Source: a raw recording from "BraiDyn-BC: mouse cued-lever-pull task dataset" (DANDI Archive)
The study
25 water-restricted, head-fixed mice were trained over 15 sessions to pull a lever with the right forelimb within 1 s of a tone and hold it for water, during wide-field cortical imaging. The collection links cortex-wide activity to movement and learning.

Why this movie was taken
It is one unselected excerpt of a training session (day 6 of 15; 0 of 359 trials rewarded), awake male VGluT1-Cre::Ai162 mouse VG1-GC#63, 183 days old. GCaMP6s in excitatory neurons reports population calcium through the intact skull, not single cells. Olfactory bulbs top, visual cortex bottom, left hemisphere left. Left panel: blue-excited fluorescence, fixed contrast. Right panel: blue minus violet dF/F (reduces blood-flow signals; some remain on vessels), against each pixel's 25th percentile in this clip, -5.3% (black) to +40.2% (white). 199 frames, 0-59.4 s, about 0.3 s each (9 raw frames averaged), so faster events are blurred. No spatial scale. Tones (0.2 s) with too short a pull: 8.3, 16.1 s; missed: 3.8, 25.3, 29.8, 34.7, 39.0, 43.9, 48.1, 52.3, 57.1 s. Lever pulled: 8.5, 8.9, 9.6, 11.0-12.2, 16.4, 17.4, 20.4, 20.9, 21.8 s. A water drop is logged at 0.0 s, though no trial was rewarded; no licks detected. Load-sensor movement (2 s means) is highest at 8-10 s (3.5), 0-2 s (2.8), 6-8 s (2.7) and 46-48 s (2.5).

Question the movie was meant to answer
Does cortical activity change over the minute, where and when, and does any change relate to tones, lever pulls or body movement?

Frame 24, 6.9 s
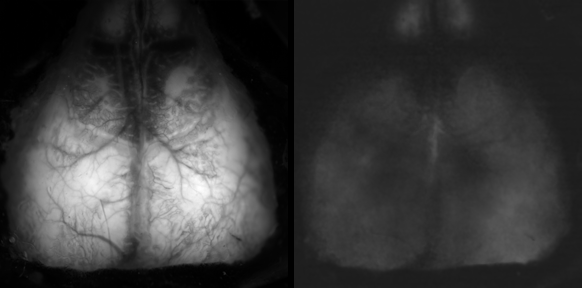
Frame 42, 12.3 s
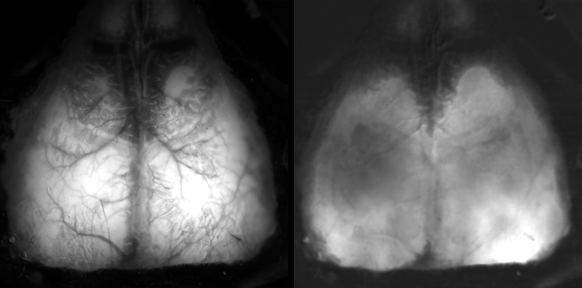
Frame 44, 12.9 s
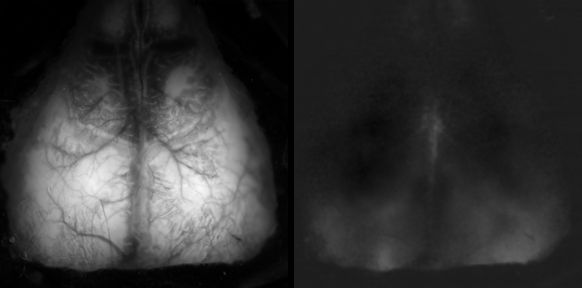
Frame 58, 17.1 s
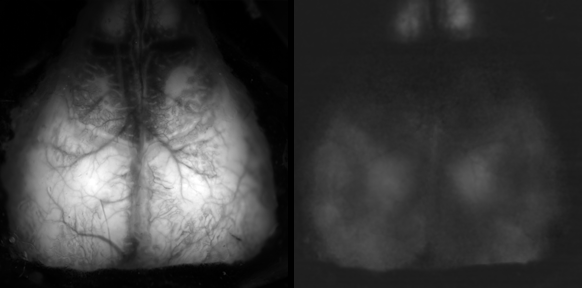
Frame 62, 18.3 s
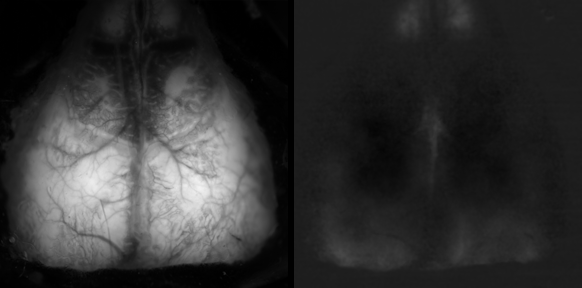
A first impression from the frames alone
Fourteen brief sheet-wide discharges in one minute, mostly unrelated to task events. Excitatory cortex repeatedly jumps across both hemispheres within about one frame and collapses in roughly 0.6 s, then often falls below reference. Most bursts have no tone or pull at onset, and nine come after pulling stops. The bulbs hardly follow, so a flash of the illumination is unlikely. Interictal-like events are known in some GCaMP6 lines, but were usually anterolateral and weak in visual cortex. Several bursts here peak posteriorly, so either this line has an undescribed form or these are brief arousal or facial-movement events. The movie cannot tell these apart.

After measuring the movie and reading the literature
Brief whole-cortex flashes in one mouse's session
In one minute of an unrewarded session, one mouse's whole cortex lit up 15 times in bursts of about two-thirds of a second, 10 of them without a recorded tone or lever pull just before; the cause is untested, and two days later the only comparably sharp bursts in this mouse's clip came at lever pulls.

The deciding tests could not be run: no face or pupil video, no 30 Hz frames, no electrical recording, no sight of the authors' Fig. S2. What follows is therefore a confirmed observation with an untested cause, from one clip of one mouse.

The observation holds. The cortical mean shows 15 events of 14.5-26.8% prominence, 0.45-0.95 s wide, with 77-100% of cortical pixels above 10%. In 12 of 15 most of the rise falls in one frame. They are in the raw blue fluorescence with little estimated violet change, and bulbs hardly follow. Nine-frame averaging blurs them and hides propagation within 0.3 s, so 'at once' means within a frame and true peaks may be sharper. It cannot create 10-25% steps. The 25th-percentile reference sets the zero, so 'below reference' is relative. A one-minute excerpt gives no rate for the session.

'Mostly unrelated to events' must be narrowed. Ten of 15 have no tone or pull just before; seven of 15 also have load below 1; six of 15 sit in bins of 1.0 or more. Coincidence with tones, pulls and load is at chance, but mean cortical signal correlates with load (r=0.48).

Other movies cut both ways. Narrow peaks of at least 10% number 15 here, 4 on day 8 in the same mouse, 0 on day 15, 2 in GC53 and 0 in two other mice. All 4 on day 8 are near pulls, and 8 of 8 abrupt jumps there start with a pull, so a steep cortex-wide rise is a normal movement response in this animal. GC53, still and missing tones, has 9 smaller narrow events without pulls. Against simple movement, late bursts show no load rise, fade faster than day-8 pull jumps (0.19 v 0.52 left, overlapping, uncorrected p=0.023) and match their map only moderately (0.63). An apparent onset shift of the image is registration bias.

I favour unlogged alerting or facial movement, or quiet-wake synchrony (about 60%, inference). Interictal-like activity is a serious rival (about 35%): size, brevity, symmetry and rate match PMC5604087, although 11 of 15 are posterior-weighted and published events usually are not. The source states its animals showed no aberrant short, large activity. What is left as new is a clip that resembles that class and deserves checking against the session's own video.

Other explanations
1. Interictal-like (epileptiform) events of GCaMP6 lines, about 35%. FOR: an outlying narrow, high cluster by the published prominence/width measure, 15 here v 0-4 per other clip at 10%; bilateral; 0.25 per s; shortest spacing 1.5 s; all match PMC5604087. AGAINST: no comparable spontaneous burst in the day-8 and day-15 clips; posterior mean largest in 11 of 15, while published events are usually anterolateral and weak in visual cortex; maps vary between bursts; similar widths in GC53's small events; authors report no such signs. No electrical recording, so neither supported nor excluded directly.
2. Illumination, subtraction or splice artefact, under 2%: violet change small, bulbs hardly follow, maps differ, decay takes several frames.
3. Brain displacement as cause, under 3%: shifts are at most about 0.18 px. The onset shift looked like a hidden twitch but follows the brightness gradient (rho 0.90 here, 0.87 day 8; r=0.85 outside bursts); likely registration bias, no evidence on movement either way.
4. Tone or pull responses for all bursts, about 3%: no excess coincidence, though 5 of 15 have one at or just before onset.

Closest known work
PMC5604087 (Steinmetz 2017; opened), the nearest: brief, >10% dF/F, bilaterally symmetric flashes in awake GCaMP6 mice at about 0.1-0.5 Hz, tied to LFP. Same: size, brevity, symmetry, rate. Differs: usually anterolateral; Ai162 is not in its tables (nearest, Slc17a7;Camk2a-tTA;Ai93, 1 of 5 mice); no LFP here; 11 of 15 are posterior-weighted. Left as new: a clip resembling this class in one VGluT1-Cre::Ai162 mouse, in a dataset stated to be free of it; identity unproven.
PMC12307678 (source; opened): denies such activity.
PMC6086366 (Daigle 2018): not in the open collection, not read.
Seen only as search abstracts: PMC7835516 (burst suppression, isoflurane, rats) and PMC6331430 (wake cortical states); PMC5550430 (drug-induced interictal events in V1), a check.
PMC7324787 (opened): matches only list genotypes (Ai148); none on epileptiform activity.

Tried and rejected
Movement from image registration: onset jumps exceeded other frames (0.085 v 0.035 px, p=0.0002) and a synthetic flash did not bias my own measure, but shifts follow the brightness gradient: rejected. Peripheral roughness rises at bursts but follows brightness: not used. Locking to tones, tone anticipation (4 v 2.75, p=0.29), pulls and load: no support; the same kind of coincidence test detects pull-locking on day 8. My first draft said unexplained events were absent from all five other movies; GC53 has a weaker form, so this was narrowed. Searches 11, 17, 18, 23, 24, 25, 28, 29, 34, 37 found no report of such events in Ai162 cortex.

